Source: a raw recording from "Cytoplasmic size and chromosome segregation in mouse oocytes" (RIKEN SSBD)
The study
The authors artificially halve or double the cytoplasm of mouse oocytes, film controls alongside, and ask whether cytoplasmic size affects the spindle, which has no centrosomes, and the chromosomes in meiosis I.

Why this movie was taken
It is one recording of many, collected to compare oocytes of different cytoplasmic size. Whether this oocyte is halved, doubled or control was not recorded, nor was its stage at the first frame. It was not chosen for what it shows and may be uneventful. Left: confocal fluorescence, maximum projection of 11 planes 4 µm apart; green (EGFP) is probably spindle microtubules and magenta (mCherry) probably chromosomes, both inferred. Right: transmitted light, middle plane only. Field 53 µm, 0.119 µm per pixel; 198 frames about 5.03 min apart, 0 to 989.9 min. Projection hides depth. Images are smoothed, gamma 0.8, fixed contrast per channel; bleaching is uncorrected. Twenty frames are missing and black. Whole-field jumps are probably microscope re-centring.

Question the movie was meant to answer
How do the green and magenta signals and the outline of the cell change over time, and when?

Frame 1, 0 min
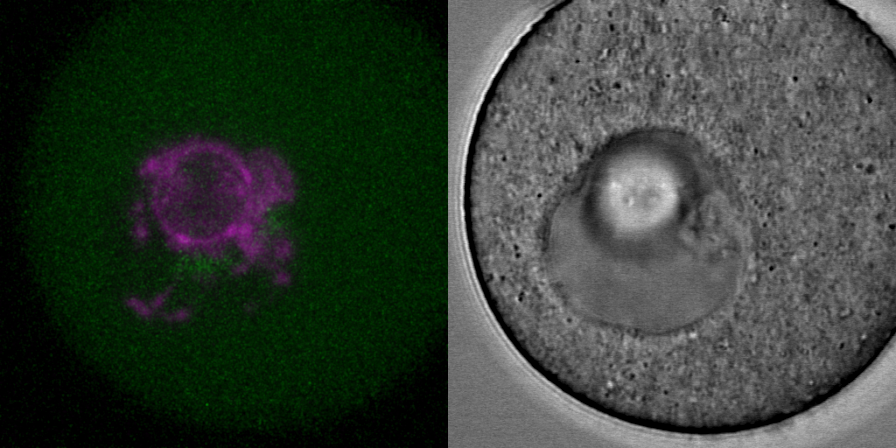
This mouse oocyte is still in prophase I, before nuclear envelope breakdown. Its germinal vesicle, the large nucleus about 24 µm across, keeps a sharp border that excludes the granular cytoplasm, and a prominent nucleolus remains inside. The presumed chromosome marker rims the nucleolus, with clumps alongside and a few farther away, which fits the nucleolus-surrounding chromatin of a fully grown oocyte, perhaps starting to condense.

In other mouse oocytes, high cAMP keeps Cdk1 low during this arrest. When Cdk1 rises, the envelope breaks down, and microtubules nucleated by acentriolar organizing centres and around chromosomes assemble into a ball and then a bipolar spindle. Bivalents align, the spindle moves to the cortex along actin, and a small polar body takes one set of homologs.

There is no spindle yet. The presumed microtubule marker is mostly diffuse in the cytoplasm, with faint patches overlying the nucleus in projection, possibly organizing centres on its envelope.

The experiment asks whether cytoplasmic volume, which sets the supply of spindle components and dilutes nuclear factors, alters spindle assembly and chromosome control. The visible arc suggests a cell about 56 µm wide, small for a full-grown oocyte, so it may be a halved one, but that is a guess.

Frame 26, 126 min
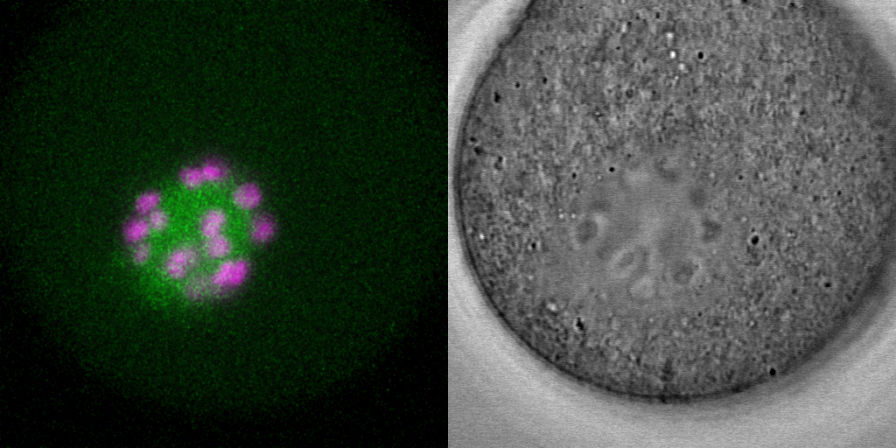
Between 0 and 20 min the oocyte resumed meiosis: the germinal vesicle lost its border, the nucleolus disappeared and the chromatin condensed into a tight, branched cluster. Cdk1 activation probably drove all three.

Microtubules were barely detectable beside the chromosomes at 20 min, but surrounded them by 40 min and formed a compact mass by 60 min. In other mouse oocytes, Ran-GTP around chromatin and acentriolar organizing centres promote this assembly. By 85 min the mass had grown and the chromosomes had separated into individual bodies, probably bivalents, carried outward as microtubules filled the centre. The spindle region now excludes cytoplasmic granules.

At 126 min the chromosomes lie mostly around a microtubule core, in a ring about 17 µm across. This fits early prometaphase, before tight alignment. The mass was longer at 85 min and looks rounder now, but the spindle may have turned toward an end-on view, so neither bipolarity nor its loss can be judged in projection.

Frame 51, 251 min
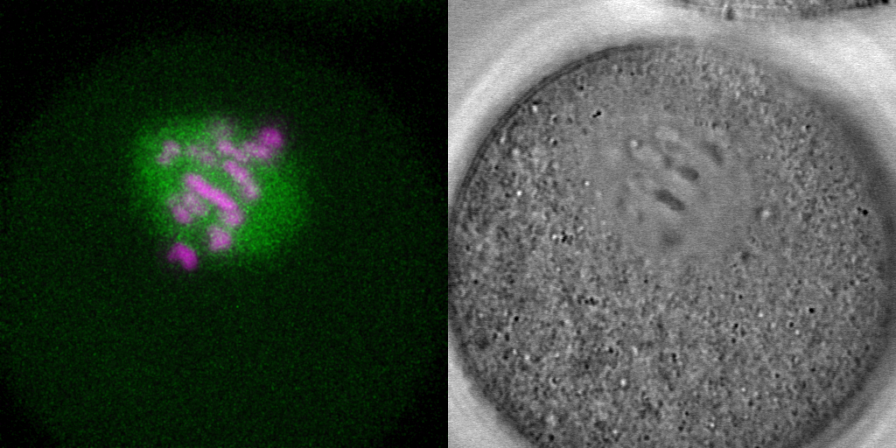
The oocyte has built a bipolar spindle and is gathering its bivalents around the spindle's middle, though they are not yet tightly aligned. Until about 166 min the chromosomes still studded a roundish microtubule mass. By 191 min the mass had lengthened, and at 211 min it was a barrel about 24 µm long and 15 µm wide, with chromosomes in a broad band across it. In other mouse oocytes, kinesin-5 slides antiparallel microtubules to push the ball into this shape (PMC12457643), although some of the apparent lengthening could be a turn into side view.

Several bivalents are now drawn out along the spindle axis, the longest about 7 µm, which suggests opposing pulls on paired homologs. Others sit at the spindle's sides, resembling the known prometaphase belt. No homologs have visibly separated.

The axis swung steadily through roughly 90° from 191 to 251 min, by rotation of the spindle or the whole oocyte. The spindle remains off-centre without clear migration. The fuller outline still gives a cell about 55 µm across, unchanged since the start, so the halved-oocyte guess stands but gains no support.

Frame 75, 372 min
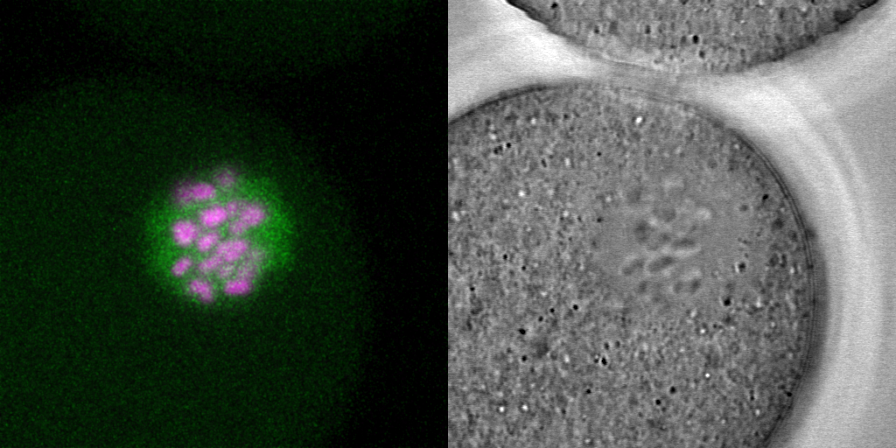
The oocyte has tightened its bivalents into a metaphase-like plate, and no homologs have visibly separated. The chromosome band was still loose at 271 min, but by 291-312 min it was a plate about 5-6 µm thick across a spindle about 22 µm long. This fits more stable attachment of paired homologs to opposite poles, with balanced pulling holding them at the equator.

Alignment stays dynamic. One chromosome body lay about 7 µm off the equator at 271-281 min and none did at 291 min. From 302 min another moved out toward the opposite pole, reaching its tip by 312-317 min, while a fainter body stood about 5 µm off on the other side. The body nearest that pole was then 6 µm out at 327 min, 4 µm at 337 min and beside the plate by 347 min, so the stray probably was a bivalent tied mainly to one pole that later congressed. A lagging bivalent like this can hold anaphase back through the spindle checkpoint, though whether it does here is unseen.

By 372 min the microtubules form a disc about 17 µm across, studded with separate chromosomes. The spindle has probably turned nearly end-on, since mass and plate changed together. Between 352 and 367 min its centre also came closer to the cortex in projection, from about 18 to 14 µm. That fits migration, but rotation of the whole oocyte could contribute.

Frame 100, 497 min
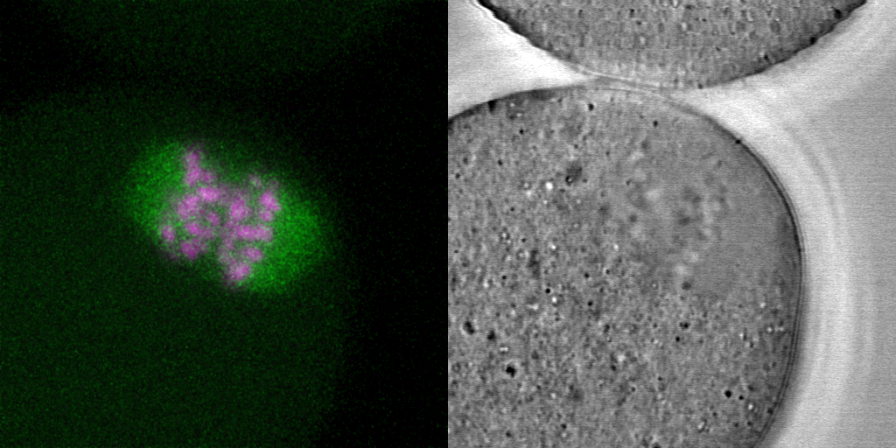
The oocyte has entered anaphase I, and its homologs are now moving apart. From 372 to 432 min the spindle stayed nearly end-on, with roughly twenty separate chromosome bodies spread over a disc. That fits the 20 bivalents of a mouse oocyte and favours a turned plate over the loosened alignment I left open.

By 477 min the spindle had tilted back into view and the bodies looked smaller and more crowded, possibly just separating. At 497 min two chromosome groups lie about 7 µm apart in projection, within a spindle about 25 µm long. The checkpoint was probably satisfied, letting APC/C trigger separase, which in other oocytes cleaves arm cohesin while protecting centromeres. This comes about 8 h after envelope breakdown.

One spindle end now lies about 3 µm from the cortex, and the granule-free zone reaches it, suggesting migration, although tilt and elongation could contribute. No cortical bulge is visible yet, and overlap prevents judging lagging chromosomes.

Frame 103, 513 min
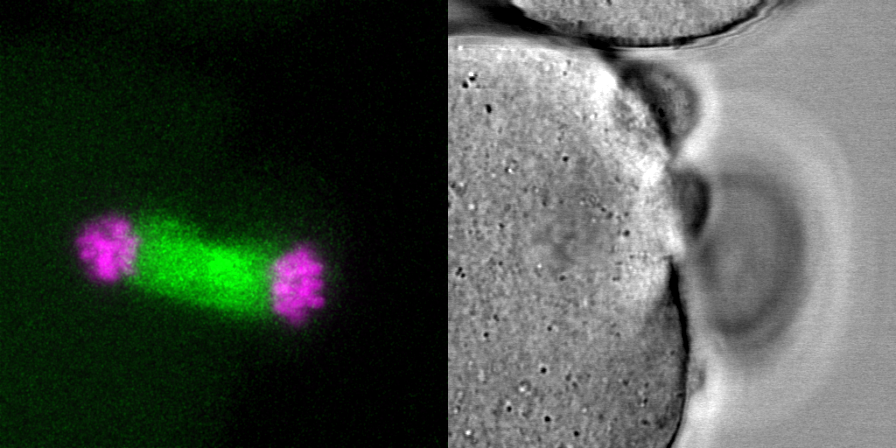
The oocyte has carried homolog segregation through late anaphase I and is pushing one set out into a forming polar body. The two chromosome groups moved from about 7 µm apart at 497 min to 17 µm at 502, 21 µm at 508 and 23 µm at 513, fast at first and then slowing. By 508 min they cap the spindle ends and little microtubule signal remains beyond them, which fits movement to the poles plus spindle elongation. No chromosome is visibly left between the groups, arguing against gross lagging.

The cortex near the outer spindle end began blebbing by 502 min, probably through actomyosin contraction. By 513 min the outer group overlies a large out-of-focus protrusion, while the other stays over the oocyte. The microtubules are densest near the protrusion's base, suggesting that the midzone is being bundled and perhaps squeezed by a furrow. This strengthens the case for cortical positioning, but cytokinesis is not yet visibly complete.

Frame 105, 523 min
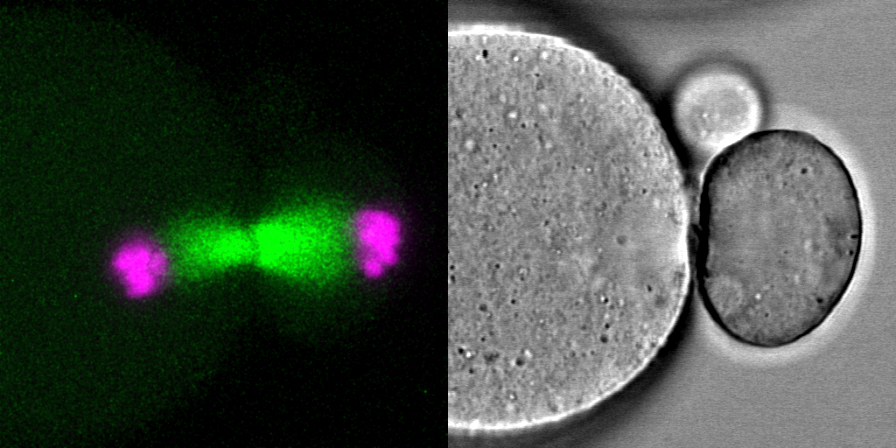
The oocyte has nearly finished its first meiotic division, and a cleavage furrow has separated most of the polar body from it. The furrow squeezed the midzone between 513 and 518 min, and by 523 min the microtubules form two cones meeting at a waist about 4-5 µm wide, exactly where the two cells touch. This confirms the furrow suspected earlier. The thin dim line across the waist is probably the dense antiparallel overlap of a forming midbody, which often excludes label. Continuous microtubules suggest abscission has not occurred.

The chromosome groups reached 27 µm apart at 518 min and 28-29 µm at 523 min. The 5 µm step by 518 min is larger than the one before it, probably because the axis tilted back into view as the protrusion came into focus; the last step is only about 1 µm. Each group became more compact. One lies in each cell, with none visibly left in the bridge.

The polar body measures about 19 by 26 µm, beside an oocyte now about 53 µm across. It is large for this oocyte, as might happen when a spindle of fairly constant length divides a small cell. A nearby round body without chromosomes is probably a bleb or cytoplasmic fragment.

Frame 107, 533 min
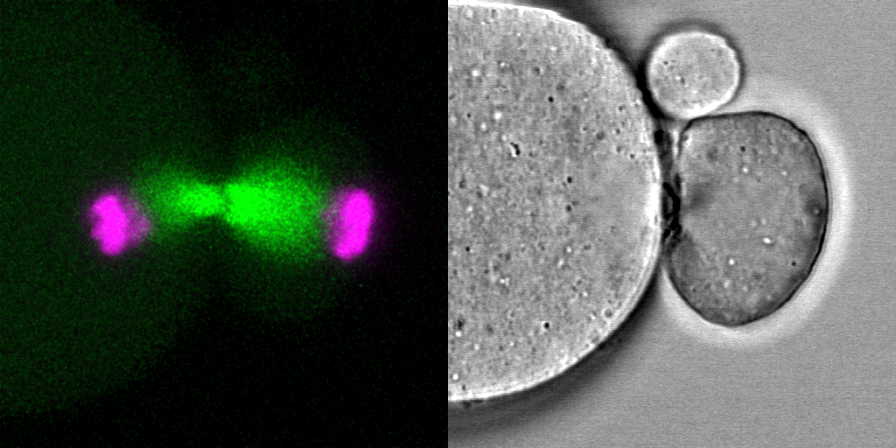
The oocyte has stopped pulling its two chromosome sets apart and is now mainly tightening the bridge to the polar body. The sets remain about 28 µm apart, as at 523 min, so the anaphase movement has reached a plateau. Meanwhile the microtubule waist narrowed slightly, from about 4.5 to 4 µm, consistent with continued furrow ingression and midzone bundling by antiparallel crosslinkers. The thin dim line still crosses it, strengthening the midbody reading. Microtubules remain on both sides, so abscission probably has not happened.

Each chromosome set now looks like a plate about 4 µm thick, set across the spindle axis. This may be tighter packing at the poles or a turn into edge-on view. Fainter chromosome signal on each plate's midzone side could be trailing arms or a tilted edge; no separate laggard is visible.

The polar body keeps its size but indents beside the bridge, where the membrane looks crumpled, probably from furrow tension. Its half of the midzone remains the brighter and broader one.

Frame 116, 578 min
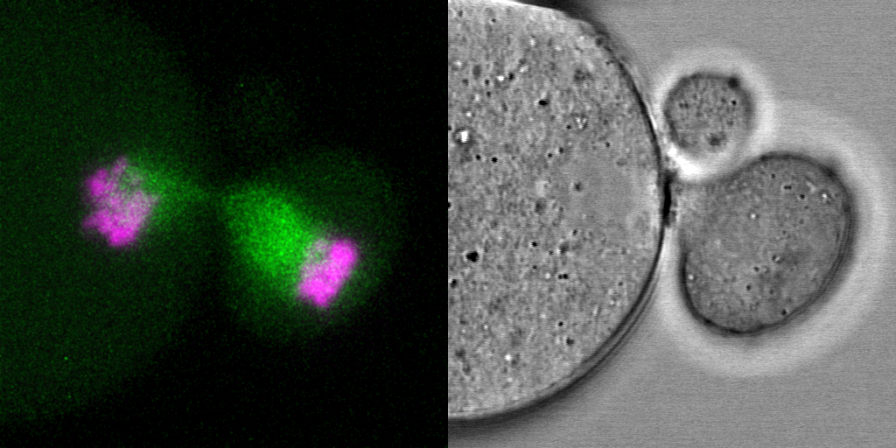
The oocyte has largely dismantled its anaphase midzone and may be starting its meiosis II spindle. The microtubule waist thinned to a fine thread by 573 min, and at 578 min almost no label crosses it. That fits bundle disassembly as cytokinesis ends, but label can be excluded from a midbody, and a membrane neck still appears to join the cells, so abscission is unproven. After 563 min the rounded polar body swung about this neck, as if on a flexible hinge.

The chromosome sets drew slightly closer early, from about 28 to 26 µm by 548 min, but were again 27-28 µm apart at 563-573 min, so the dip fits tilt better than a lasting relaxation of the midzone.

By 573-578 min the oocyte's compact plate had loosened into a cluster of distinct, still condensed bodies, with microtubule signal now overlapping them. In other mouse oocytes Cdk1 rises again without nuclear reformation, and chromatin renews microtubule assembly. The polar body's set shows similar overlap but stays more compact, and its half of the midzone persists longer.

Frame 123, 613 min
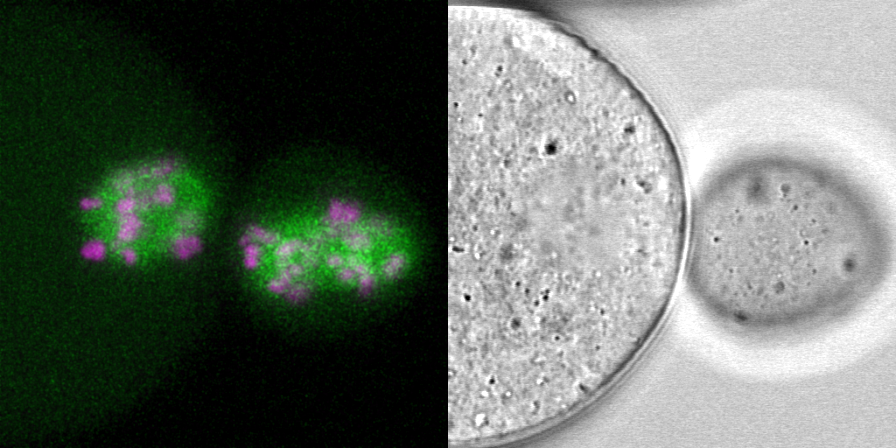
The oocyte and its polar body have both gone straight into building new microtubule arrays, which confirms the suspected start of meiosis II. By 593 min no midzone label remained between the cells. The oocyte's condensed chromosomes lay mostly around a microtubule mass already about 10-12 µm across, and by 613 min they stud a roundish array about 13-16 µm across, still near the cortex. This resembles its early meiosis I ball, and the mass formed at least as quickly: within about 15-20 min of the chromosomes loosening, against roughly 25 min after envelope breakdown. Cdk1 may rebound quickly in cytoplasm already primed for assembly. Bipolarity and alignment are not yet evident.

The polar body's chromosomes moved from its far side to its centre by 593 min. Its array then lengthened to about 22 µm, nearly spanning the cell, with chromosomes scattered along it. Its unusual size probably gives it enough tubulin and M-phase activity to follow the same programme, though elongation alone does not prove a working spindle.

At 613 min the two cells show a clear boundary and no visible neck, so abscission is likelier, but a thin bridge could lie out of plane.

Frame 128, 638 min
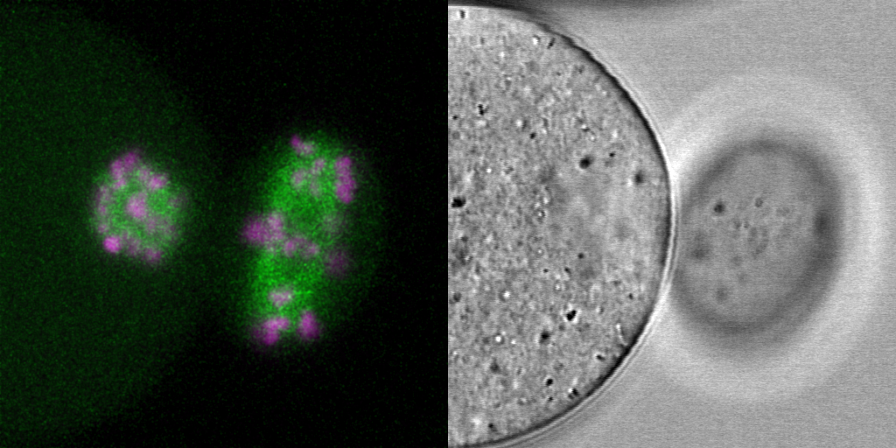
The oocyte keeps its meiosis II array in a prometaphase-like state, while the polar body's array has outgrown it. By 638 min the oocyte's chromosomes lie mostly around a rounded mass about 12-13 µm across, still within a few micrometres of the cortex. Its microtubule signal is fainter than the polar body's, but depth or an end-on tilt could explain this, so bipolarity cannot be judged.

The polar body's array stayed about 22 µm long to 623 min and then lengthened to about 25 µm by 638 min, nearly filling the cell. Confinement may limit it, and part of the gain could be tilt. By 638 min its chromosomes sit at both ends and in a loose middle band, with microtubules between. This suggests poor biorientation, or several competing poles, rather than clear anaphase.

The polar body and its array swung together through roughly 70°, so the cell probably rolled against the oocyte. Such freedom, with no visible neck, fits abscission but could also occur on a thin tether.

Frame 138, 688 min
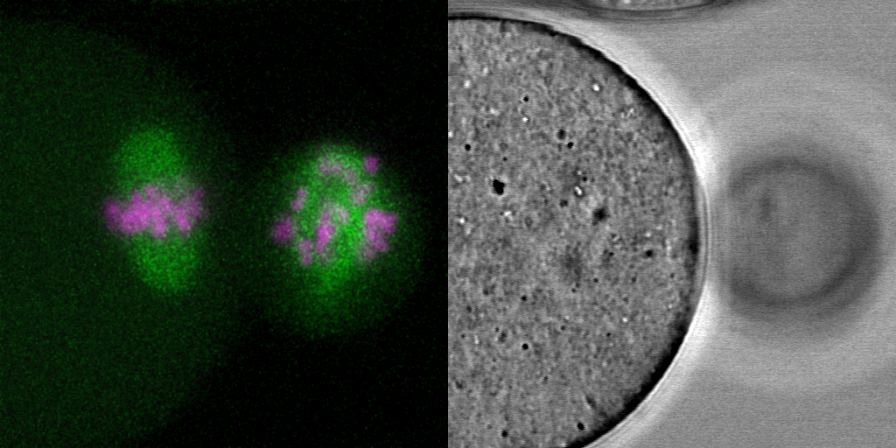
The oocyte now has a bipolar meiosis II spindle with its chromosomes gathered at the equator, a metaphase-like state. Until 653 min the chromosomes studded a round disc. Microtubules emerged on both sides of them by 663 min, and by 673 min they formed a band across a barrel. This quick appearance probably reflects partly an already bipolar spindle turning from end-on to side view, since the disc and band are similarly wide. By 688 min the spindle is about 20 µm long, shorter than in meiosis I, with a plate about 6 µm thick. It lies near and roughly parallel to the cortex. In other mouse oocytes, Emi2 restrains APC/C and holds this state until fertilization; arrest here is not yet shown.

The polar body's chromosomes remain scattered through its microtubules without a plate, supporting poor biorientation. Its array looks shorter, about 18-20 µm, after 663 min, but the cell's outline also became rounder, so it probably tilted; the end clusters may therefore be overlapping the middle rather than congressing.

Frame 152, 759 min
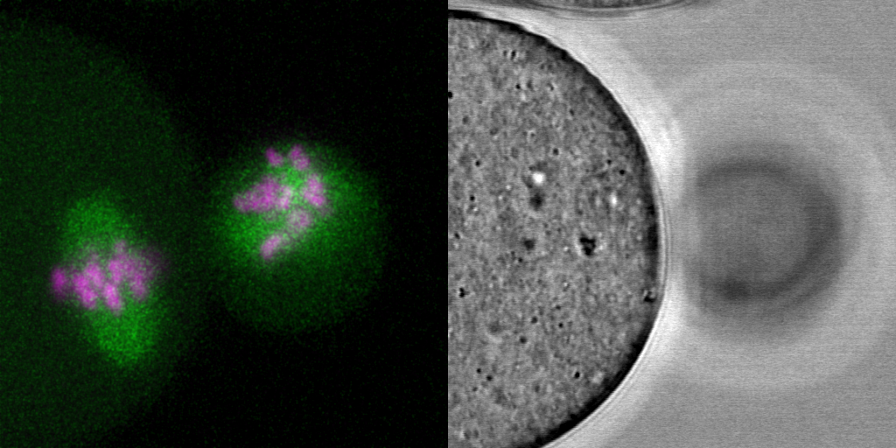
The oocyte is holding its meiosis II spindle in a metaphase-like state: over 71 min the spindle stays bipolar at about 20-22 µm and no sister chromatids visibly separate. This fits arrest with APC/C restrained, but meiosis I also waited hours, so it isn't proof. The plate is maintained imperfectly. At 724 min one chromosome body stood off toward a pole, and by 734 min it had rejoined the plate or become hidden in projection.

The spindle rocked through tens of degrees and back, and shifted along the cortex relative to the polar body, probably through rolling of the oocyte or slipping between the cells as well as spindle movement. It now lies obliquely, with one pole apparently 3-4 µm from the cortex and the other over 10 µm, so the parallel position at 688 min wasn't fixed.

The polar body still forms no plate. Its chromosomes crowd toward one side, while its microtubule signal looks more diffuse, suggesting a weakening array, although rolling could contribute.

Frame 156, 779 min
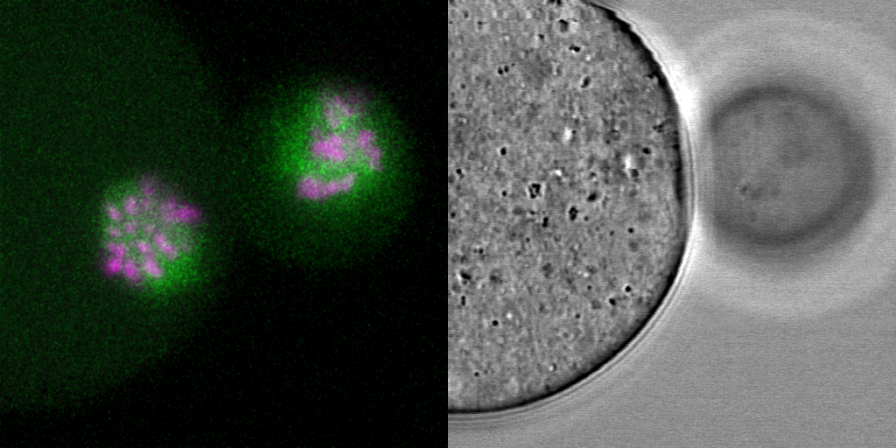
The oocyte is still holding a metaphase-like meiosis II spindle, which has swung from side view to nearly end-on. The band across a barrel at 759 min became a disc by 764 min, faced us almost squarely at 769-774 min, and by 779 min tilted slightly, with microtubules showing beyond one edge. That speed and partial reversal fit a turning spindle better than disassembly. A granule-free patch beside the cortex also entered the middle plane at 764-774 min, so the oocyte probably rolled, carrying the spindle in depth.

The end-on view shows roughly twenty separate chromosome bodies over a disc about 12-13 µm across. Twenty is the number of sister pairs expected in metaphase II, so this favours sisters still joined, though overlap makes the count approximate. It also supports the end-on reading of the disc at 653 min.

The polar body's chromosomes regroup between frames without forming a plate, and its microtubule signal stays diffuse. Rolling explains part of this, so continued array weakening remains unproven.

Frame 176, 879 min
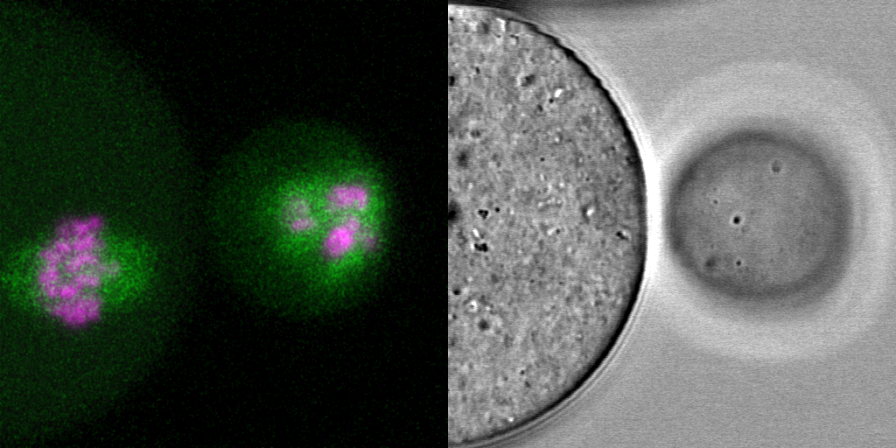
The oocyte is still holding its meiosis II spindle in a metaphase-like state, with no visible sister separation. The end-on disc at 794 min became a clear bipolar side view by 814-824 min, about 21 µm long with a plate roughly 5 µm thick. It tilted again from 829 min, was nearly end-on at 839-849 min, came back to side view by 869 min and was partly tilted at 874 min before opening out at 879 min. This confirms a turning, intact spindle. The hold has lasted about 200 min, similar to the metaphase-like wait in meiosis I, so arrest is more plausible but unproven. By 879 min the axis points toward the cortex, with the outer pole about 5 µm away in projection.

The polar body briefly gathered its chromosomes around a microtubule-rich centre at 829 min, which weakens my suggestion of steady array decline. By 879 min they form a few larger clumps toward the side away from the oocyte, with much diffuse label remaining. They may be aggregating as the array loses control, though overlap from rolling could also produce this; no nucleus is evident. The cell shifts in focus and shows no neck, still favouring completed abscission.

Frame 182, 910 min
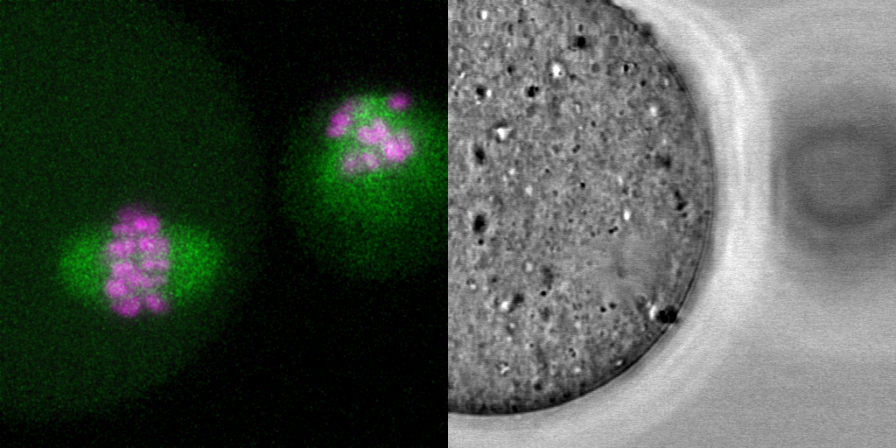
The oocyte is still holding a bipolar meiosis II spindle, now for about 235 min, a little longer than its metaphase-like wait in meiosis I. This modestly strengthens arrest. The spindle tilted at 894-899 min, showing its chromosomes as a broad disc, then returned to side view by 904 min. At 910 min it is about 19-20 µm long. Its plate looks thicker than at 904 min, with bodies in loose columns, but without elongation or a clear gap this fits tilt better than sister separation. The outer pole remains about 4-5 µm from the cortex, and a granule-free patch has entered the middle plane there, so the oocyte probably rolled or shifted in depth.

The polar body's few large clumps have opened into several smaller bodies, weakening my suggestion of aggregation: overlap probably exaggerated it. They crowd into one side, with one near the edge, amid diffuse microtubule label. No plate or nucleus has formed. The cell's strong defocus suggests that it, too, lies at a different depth.

